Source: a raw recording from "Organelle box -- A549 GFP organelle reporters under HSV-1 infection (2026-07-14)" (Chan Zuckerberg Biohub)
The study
Live A549 human lung adenocarcinoma cells, each well carrying one GFP-tagged organelle marker, are left uninfected or infected with mCherry-tagged herpes simplex virus 1 (HSV-1) at MOI 3 and imaged by spinning-disk confocal.

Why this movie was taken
It is one field of many (32 infected, 18 uninfected with this marker), collected to record organelle reporters with and without infection; nobody chose it for what it shows. This is infected well D5. Top left: GFP-PNPLA2, a lipid droplet marker, as a maximum projection that may not span the cells' whole depth. Top right: label-free phase, one plane. Bottom left: the virus's mCherry, which fills infected cells, one plane. Bottom right: Hoechst (DNA), one plane. Six frames, at 0, 3, 6, 9, 12 and 15 h after virus was added; cells can move, divide or detach unseen between them. 0.351 µm per pixel. Fluorescence has fixed contrast and gamma 0.7, and the brightest parts can saturate. No correction for bleaching, drift or focus. Uninfected fields (wells A5, B5) are the comparison.

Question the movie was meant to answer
Do the PNPLA2 signal, cell shape, nuclei and viral mCherry change over 15 h after virus is added, and if so when and in which cells?

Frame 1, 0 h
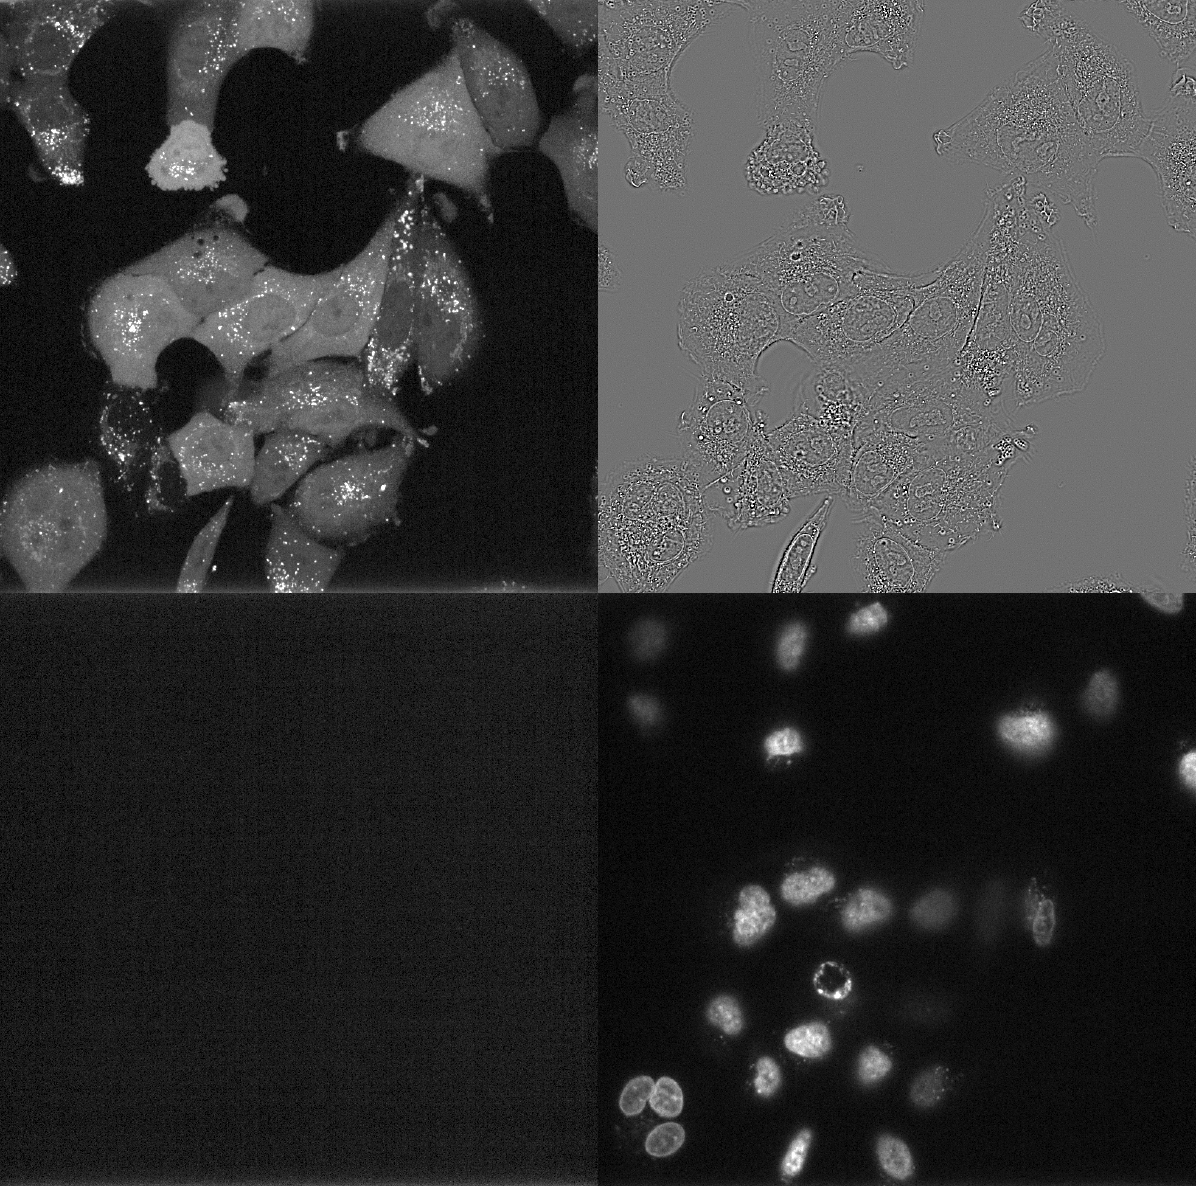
These A549 cells derive from human lung alveolar epithelium and store neutral lipid in droplets. PNPLA2 (ATGL) starts lipolysis by cutting triacylglycerol to diacylglycerol, releasing fatty acids for oxidation, membranes and signalling. The enzyme exchanges between cytoplasm and droplet surfaces, so its puncta report recruitment rather than fat content directly. HSV-1 delivers its DNA to the nucleus, expresses genes in a timed cascade and, in other work, builds replication compartments that push host chromatin aside; the experiment asks whether droplets, shape and nuclei change along with that.

At 0 h the virus has had no time to express its reporter, and mCherry is at background everywhere. Most cells are flat and spread, joined in islands. GFP-PNPLA2 forms puncta, often clustered beside the nucleus, over a diffuse pool that varies from cell to cell: two cells at the island's lower left have bright puncta but little diffuse signal, probably reflecting differing expression.

The culture is already uneven. One large cell appears to hold three nuclei, too early for virus-driven fusion. In a compact, granular cell, DNA forms a clumpy ring, perhaps early mitosis or dying chromatin. One neighbour has round PNPLA2-free holes, probably vacuoles. These features are baseline, not infection effects.

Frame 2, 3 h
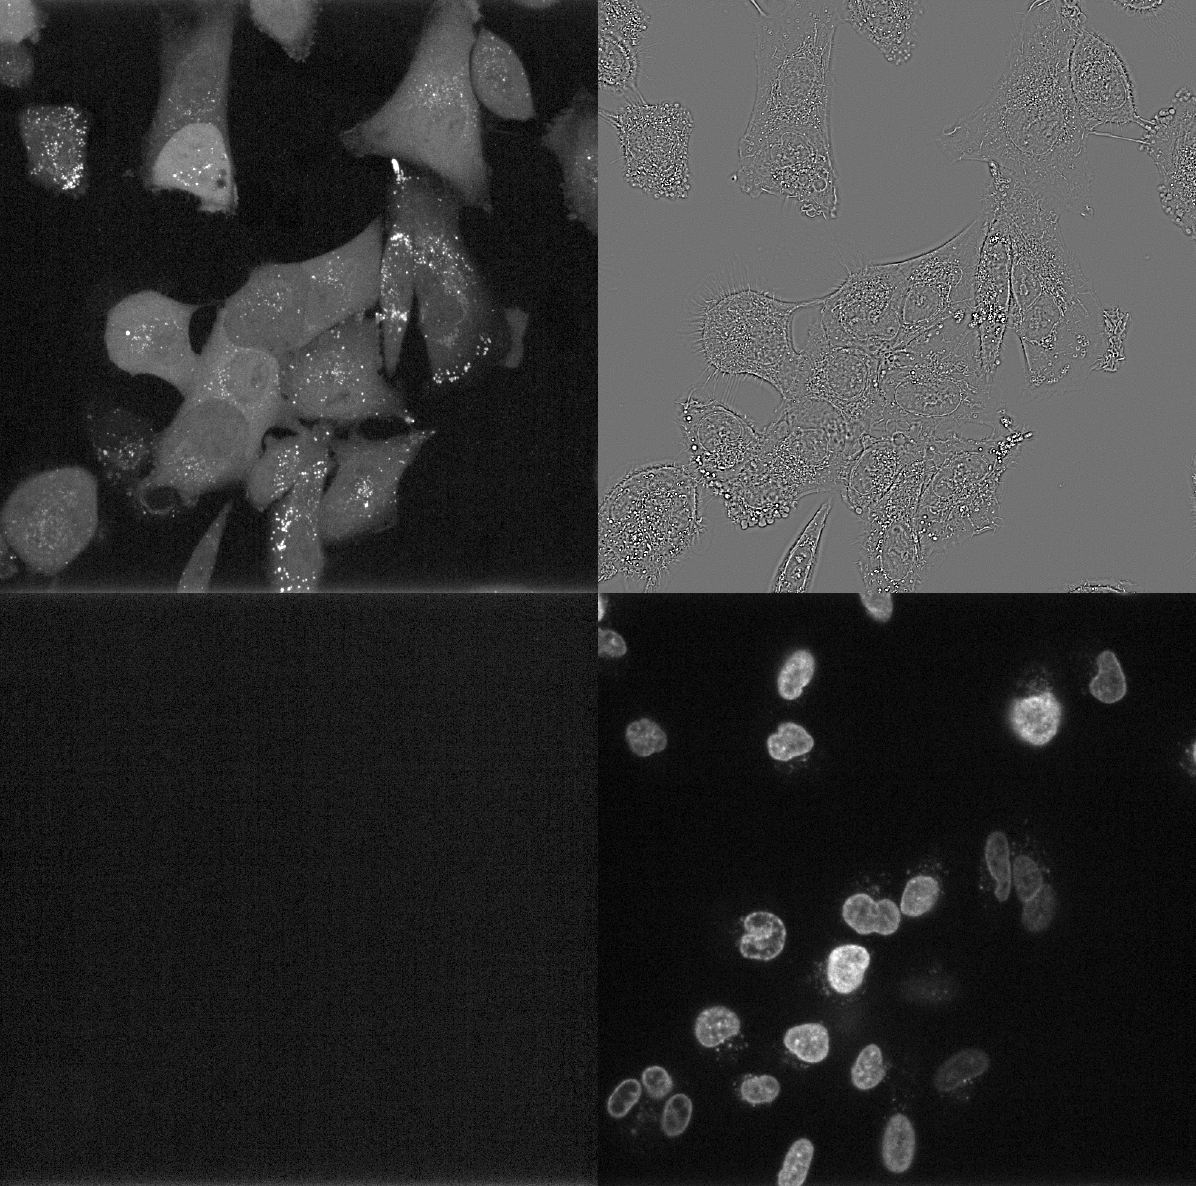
Over these 3 h the cells rearrange and several hold less PNPLA2 on their droplets, but none yet reports infection: mCherry stays at background. That does not exclude entry or immediate-early viral expression, since reporter protein must still be made, fold and accumulate.

The leftmost island cell has rounded and pulled in its margin, leaving fine radiating retraction fibres, and its notched nucleus holds condensed, clumpy DNA along the rim. Rounding with condensing chromatin fits entry into mitosis, probably prophase, better than a viral effect. The earlier DNA ring is gone, its fate untraceable. The trinucleate cell persists, and its nuclei now show clearer rims, partly because focus has sharpened.

The leftmost cell's upper neighbours keep most of their diffuse PNPLA2 but have fewer, dimmer puncta, whereas the narrow cell, its right-hand neighbour and the lower-edge cell keep bright ones. Across the field, punctate signal per cell area falls about 40%, but three of four uninfected fields lose 35–41% over the same 3 h. The loss is therefore not evidence of infection; enzyme leaving droplets, droplet shrinkage after medium change, or bleaching could each cause it.

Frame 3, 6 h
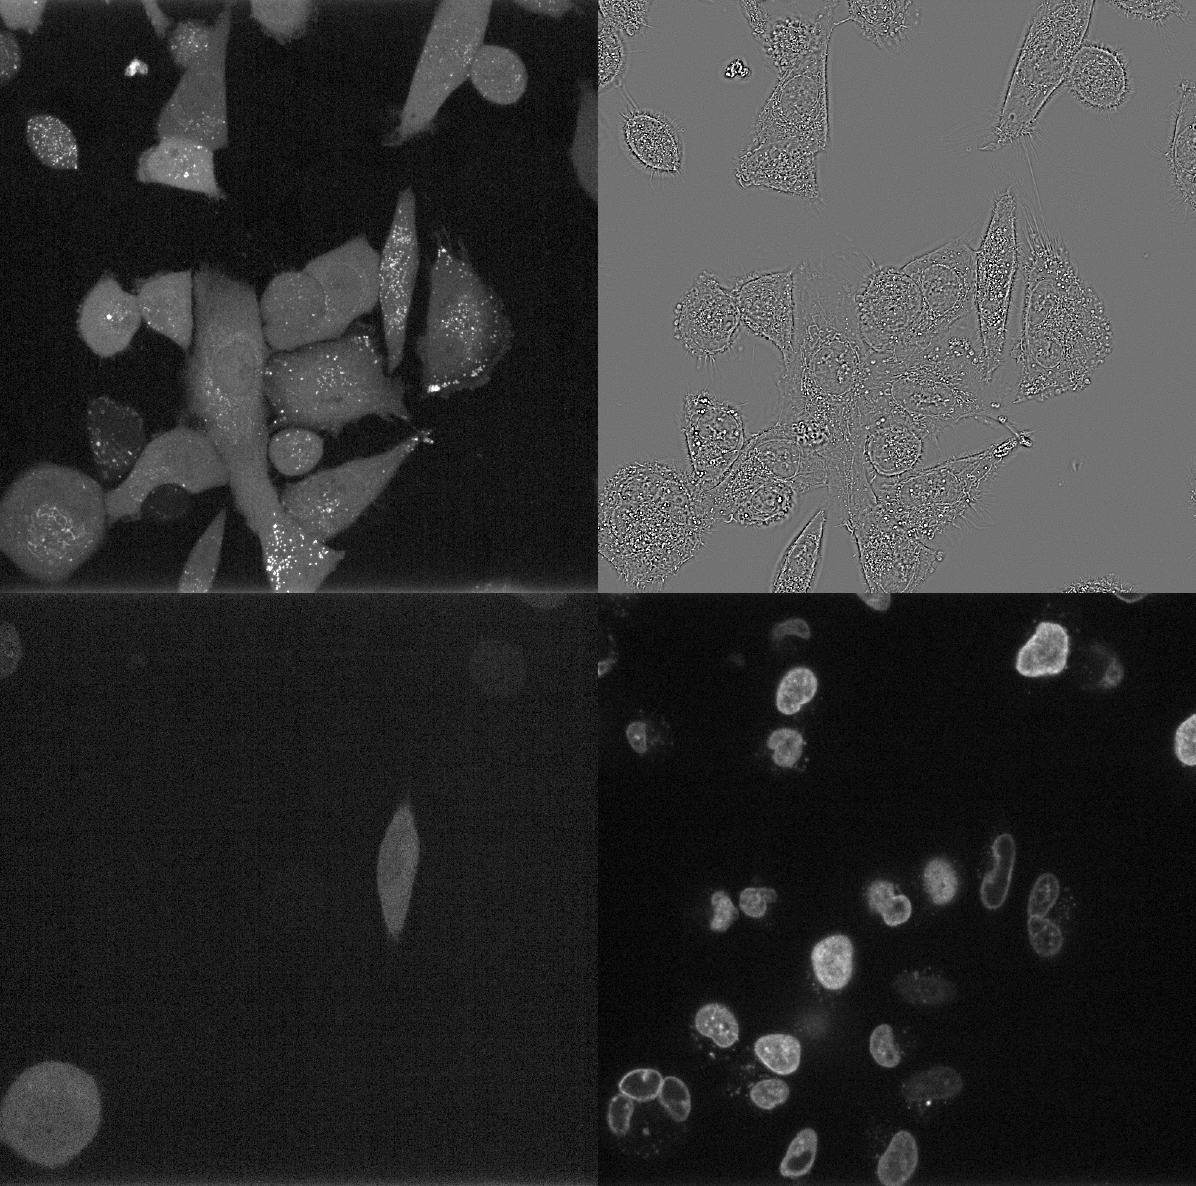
Infection now reports in a minority of cells: viral mCherry fills the narrow spindle cell and the large trinucleate cell, and is fainter in the rounded cell at upper right and one at the upper-left edge. Unequal virus dose or speed of gene expression could explain the spread; dark cells may still be infected.

In both brighter cells, DNA now outlines the nuclear rim around a dim interior, as expected if replication compartments push chromatin outward [PMC6832731], although no viral protein marks them. The trinucleate cell's rims were already visible before mCherry. The bottom-edge spindle-shaped cell has also opened a DNA-poor cavity in its nucleus while mCherry-negative, so nuclear change can come without the reporter.

The spindle cell's PNPLA2 puncta have gone from bright clusters to smaller, scattered dots, and the trinucleate cell's gather between its nuclei. The mCherry-negative binucleate neighbour has also scattered its puncta, so redistribution is not specific to reporting cells.

Two smaller mCherry-negative cells, each with its own nucleus, now occupy the place of the rounded 3 h cell. They are probably its daughters, so it completed division despite exposure to virus.

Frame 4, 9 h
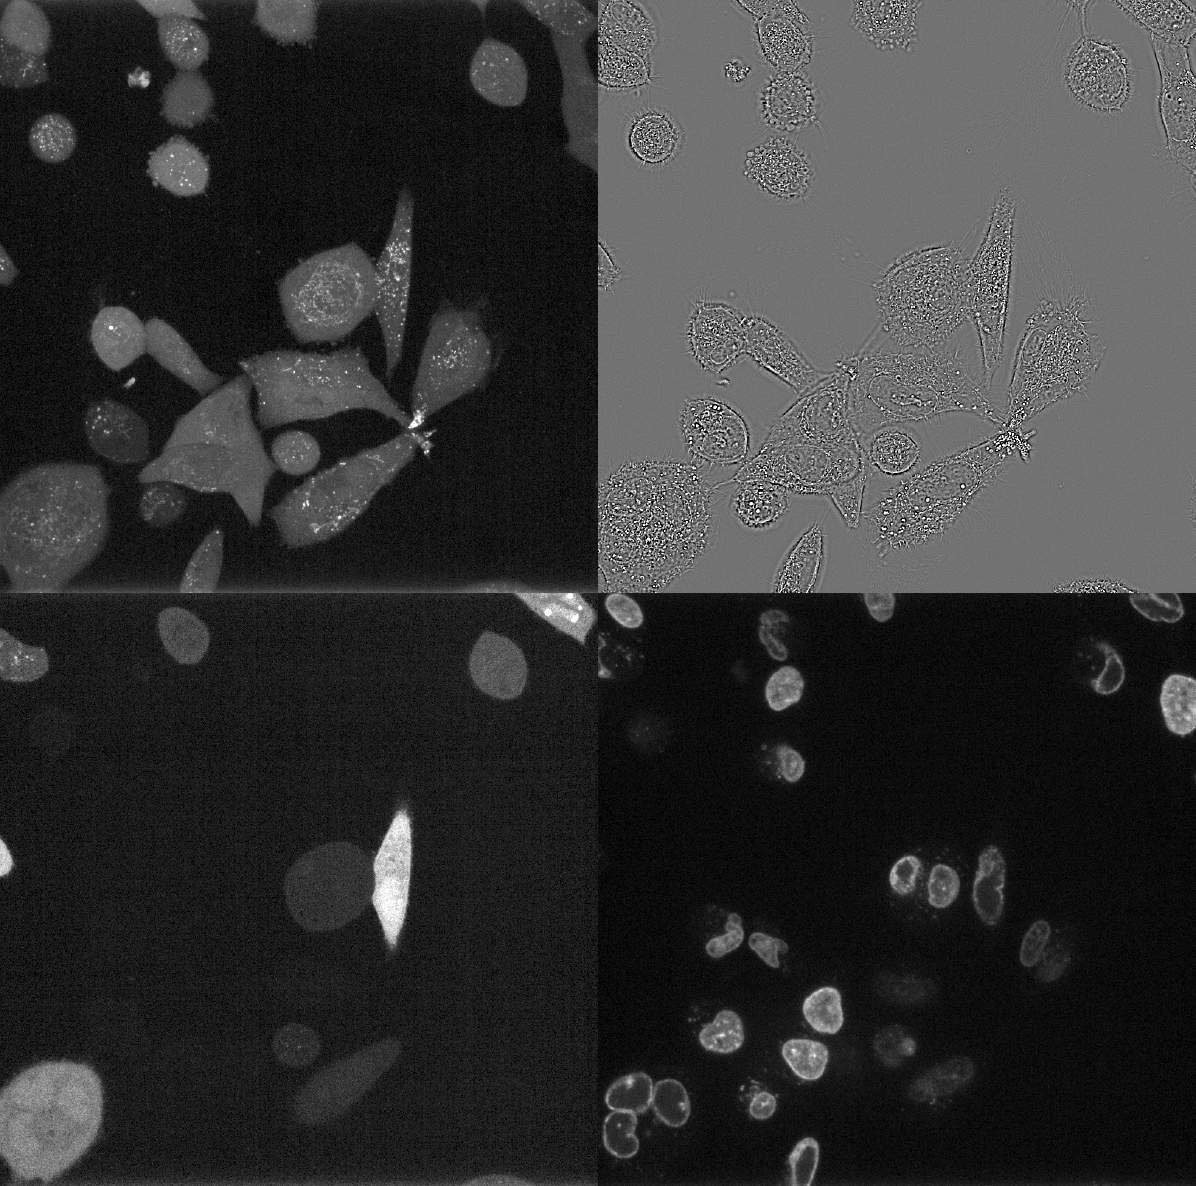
Infection is progressing asynchronously. The spindle and trinucleate cells have accumulated much more viral mCherry, while other cells are only now switching it on, including the top cell of the upper-left column, the small round cell and the elongated cell at the island's lower edge. The central cell and the round upper-left cell are barely above background. Late starters may have been infected with a slower onset or lower dose; onset varies by more than 3 h between cells in other work [PMC5671993].

The pair beside the spindle cell now shares one rounded outline, even mCherry and PNPLA2 puncta ringing the nuclei. HSV-1 glycoproteins can fuse cells, so this may be a small syncytium, though close overlap remains possible. One of its nuclei, and that of the rounded upper-right cell, now has DNA at the rim around a dim interior. The mCherry-negative bottom-edge cell's nuclear cavity has enlarged too. Uninfected nuclei at this age mostly stay filled, so that cell is probably infected ahead of its reporter.

The island is loosening: cell cover has dropped from 42% of the field at 3 h to 29% as cells retract and round, including mCherry-negative ones in the upper-left column, while uninfected fields hold or gain cover. PNPLA2 puncta have dispersed in the trinucleate cell and dimmed in the central cell.

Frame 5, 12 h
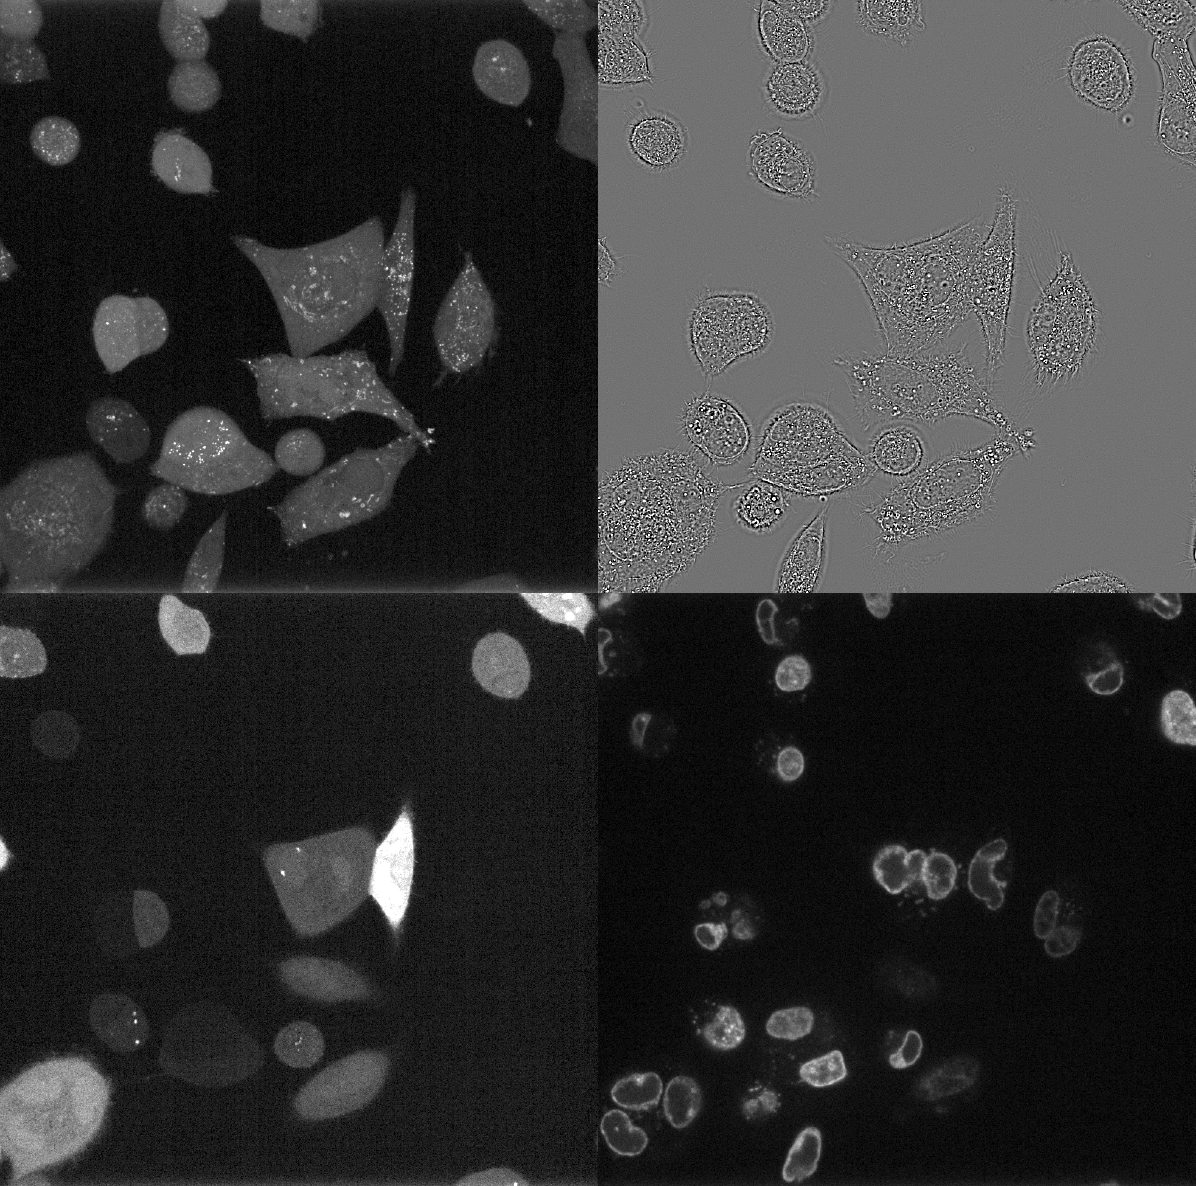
Viral gene expression has now spread through much of the island. mCherry has risen in the pair beside the spindle cell and the elongated lower cell, and has climbed from barely detectable to clear in the central cell. The vacuolated round cell at lower left also reports, with a few bright mCherry spots over its diffuse signal.

The left-hand pair, likely daughters, press together yet only one carries clear mCherry, ending sharply at their contact, so they have not fused. Its fainter member has a main nucleus with DNA at the rim, beside small separate DNA bodies. Lobed and fragmented nuclei also occur in uninfected cells, so the fragments need not be viral. By contrast, the pair beside the spindle cell shares mCherry without an internal boundary and its nuclei have drawn together, strengthening the syncytium reading; its border with the spindle cell stays sharp.

PNPLA2 does not simply decline. Puncta are bright again in the central cell and newly prominent in the upper of two weakly mCherry-positive cells to its lower left, probably reflecting renewed droplet recruitment or growth. The right-hand cell has retracted to about 600 µm², roughly half its 6 h area, while its mCherry is still indistinguishable from background. The bottom-edge cell is also dark, with DNA still at its nuclear rim, as in infected rather than uninfected nuclei.

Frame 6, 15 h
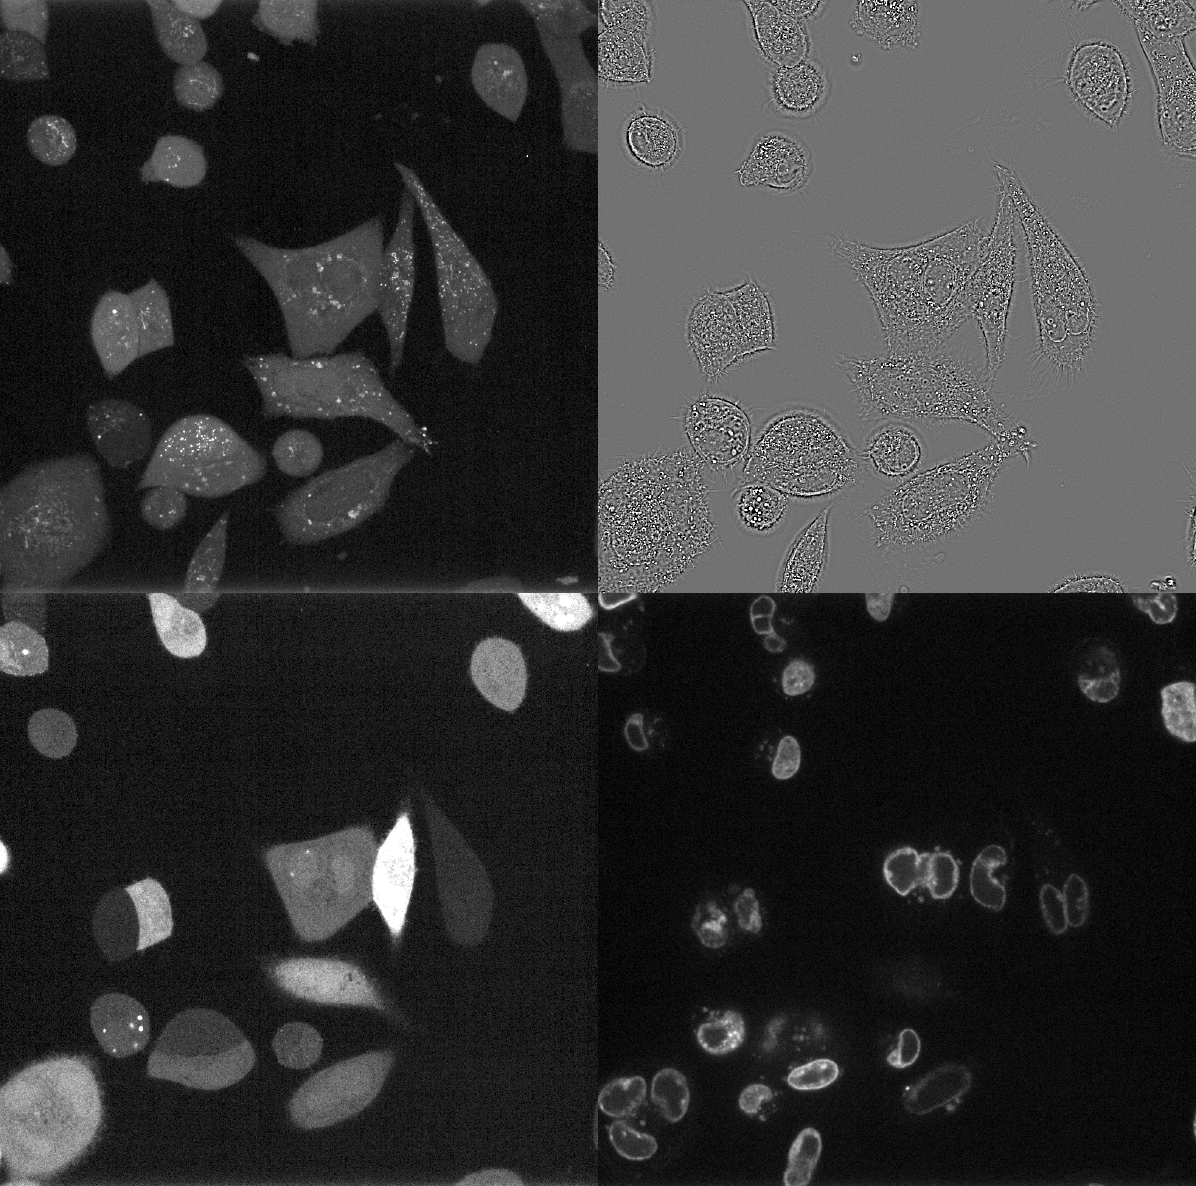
Viral gene expression keeps rising, still asynchronously. mCherry climbs three- to fivefold in the central cell and the right daughter of the left-hand pair, strengthens in the faint left daughter, and first clearly appears in the right-hand cell. The trinucleate and small round cells have roughly levelled off, and the spindle cell is near the display ceiling. The two cells to the central cell's lower left now differ in mCherry across a sharp contact, so they remain separate. The lower one's DNA has moved to the nuclear rim; its neighbour's nucleus is too blurred to judge.

The right-hand cell has re-spread from about 39 to 71 µm long, a teardrop, as its reporter came on and both its nuclei became sharply rimmed. Its 12 h retraction was therefore reversible rather than a committed step toward rounding.

PNPLA2 puncta persist late: abundant in the weaker-mCherry member of the lower pair, scattered along the right-hand cell, and coarser between the syncytium's nuclei. Droplet recruitment therefore follows no single course with reporter level. The bottom-edge cell stays mCherry-negative, and its nuclear cavity has partly refilled in this plane. No reporting cell visibly lyses. Uninfected fields at this age are crowded and well spread, with mostly filled nuclei, yet their PNPLA2 puncta and diffuse signal have weakened as much.

